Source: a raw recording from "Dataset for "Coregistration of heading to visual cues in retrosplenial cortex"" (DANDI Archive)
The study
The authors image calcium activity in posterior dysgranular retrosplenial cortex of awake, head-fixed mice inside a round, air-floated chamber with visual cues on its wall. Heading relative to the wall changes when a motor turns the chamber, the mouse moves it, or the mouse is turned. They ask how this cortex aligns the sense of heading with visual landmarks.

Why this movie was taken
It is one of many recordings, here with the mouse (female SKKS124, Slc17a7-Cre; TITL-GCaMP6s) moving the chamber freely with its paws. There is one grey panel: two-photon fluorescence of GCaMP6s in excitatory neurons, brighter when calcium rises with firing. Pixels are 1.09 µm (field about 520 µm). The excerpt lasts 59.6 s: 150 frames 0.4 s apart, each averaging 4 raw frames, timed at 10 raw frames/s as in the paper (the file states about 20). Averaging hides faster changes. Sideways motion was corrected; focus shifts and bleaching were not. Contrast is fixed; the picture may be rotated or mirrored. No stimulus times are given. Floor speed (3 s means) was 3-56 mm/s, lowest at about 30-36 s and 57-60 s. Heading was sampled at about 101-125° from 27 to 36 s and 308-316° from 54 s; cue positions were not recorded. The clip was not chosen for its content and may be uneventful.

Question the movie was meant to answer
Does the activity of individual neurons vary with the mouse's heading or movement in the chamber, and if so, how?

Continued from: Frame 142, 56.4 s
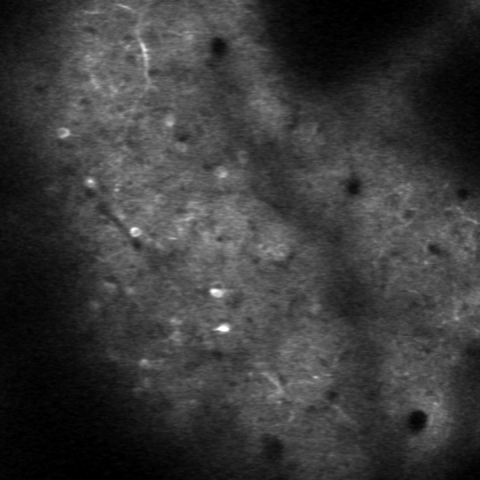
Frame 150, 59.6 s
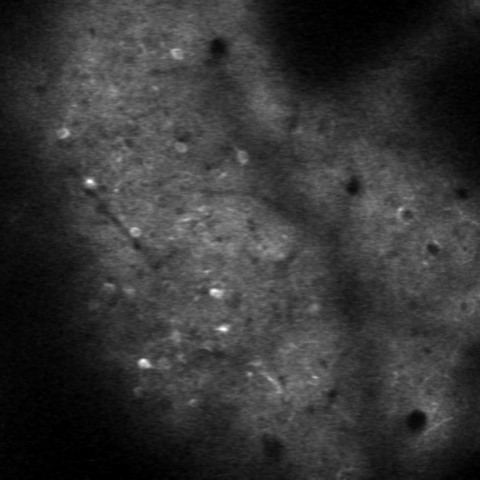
Neurons go on firing selectively while the mouse nearly stops (mean 3 mm/s) at 308-316°. The edge cell climbs from a dim-centred ring at 56.4 s to saturation by 57.2 s, then declines steadily and is a ring again by 59.2 s, fitting a brief burst. The soma at the thin vessel's upper end brightens by 57.6 s and stays high, and one at the shaded lower margin builds through the whole interval to more than twice its starting signal. Meanwhile the second very bright cell sinks into the neuropil by about 58.0 s, and the neuron beside the lower vessel dims, so its calcium falls although the heading does not change.

The upper process fades by 58.4 s and the branched one near the shadowed band appears only briefly around 57.2-58.0 s, while ring-like somata emerge nearby. Small vessel and nuclear profiles match those of the first slow spell, so depth shift probably contributes.

The second bright cell is quiet in both slow spells, but it was also dark through 46-51 s of brisk pushing and burst as the mouse slowed near 52 s. A simple speed signal is therefore unlikely, and the shared depth of the two slow spells offers another explanation for its losses there. The edge cell's burst argues against uniform suppression by slowing. This minute cannot establish directional tuning.

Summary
Excitatory neurons in this retrosplenial patch report spiking through GCaMP6s: calcium enters, somatic signal jumps within about 0.4 s, then fades over one or more seconds. In other work, such neurons combine visual and head-direction input. Here, small, changing sets of cells were active while most stayed dim. The edge cell and second very bright cell dominated early, with the edge cell jumping at 4.4 s and neighbours flaring in staggered order from 5 to 21 s. The second bright cell stayed high for much of 10-26 s, disappeared around 33.6-36.8 s, returned at 37.2 s, was lost again around 46-51 s, resurged at 52.0 s and sank away by 58.0 s. Beside the mid-field ring, a bright cell and the soma wedged against it traded places in both slow spells. Others rose at 51.2 s, and the edge cell burst again at 57.2 s. Neuropil and fine processes waxed and waned too, partly through depth drift. By 59.6 s, a largely different set of somata was bright.

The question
Partly for movement, and not for heading tuning. Individual signals clearly vary (0.0, 16.8, 37.2, 47.2 and 59.6 s). Shared neuropil signal followed speed: across twenty 3 s means the far neuropil correlated with it at about 0.66, more than for any circular shift of the record. Single cells did not follow so simply. The second bright cell was nearly absent for much of both slow spells, but also at 46-51 s while the mouse pushed at 31-49 mm/s, and it burst near 52 s as the mouse slowed; the edge cell burst at 57.2 s in a slow spell. Tissue profiles show that both slow spells shared a similar imaged depth, so some of what looks movement-linked may be refocusing. Neurons rose and fell at nearly constant heading (27-36 s, 54-59.6 s). Across the whole heading record no more cells passed a tuning test than chance predicts, although the test detects simulated tuned cells. The neuron beside the lower vessel flared twice just after headings near 309° (about 13 and 54 s), a candidate only. Tuning needs a longer record, finer heading samples and depth control.

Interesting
1. Two touching somata beside the ring alternated: the wedged one was always the brighter from 33.2 to 41.2 s and from 54.8 s on, and its neighbour mostly at other times. They may receive different inputs or inhibition, but the wedged soma tracked the change in tissue profiles very closely, so a depth shift that favours one cell over the other is at least as likely. Low confidence; image both cells volumetrically with a calcium-insensitive label.

2. A branched process beside the shadowed-band soma recurred in the same place about a dozen times (among them 2.8, 12.8, 18.4, 33.2, 46.0 and 57.6 s). It could carry repeated dendritic or axonal calcium events, or simply re-enter focus; it tends to appear when the neuropil is bright, which fits shared drive but does not exclude refocusing. Low confidence; co-express a calcium-insensitive red label, image volumetrically and trace the process to its soma.

3. The second bright cell alternated between many seconds of high signal and near absence. Recurrent or persistent drive, or intrinsic excitability, might hold it active; slow arousal could do likewise. Its 46-51 s silence during brisk pushing argues against speed as the switch. The alternation is fairly clear, the cause a guess, since saturation hides spike timing and depth was not controlled. Combine unsaturated imaging with targeted electrical recording and pupil tracking.

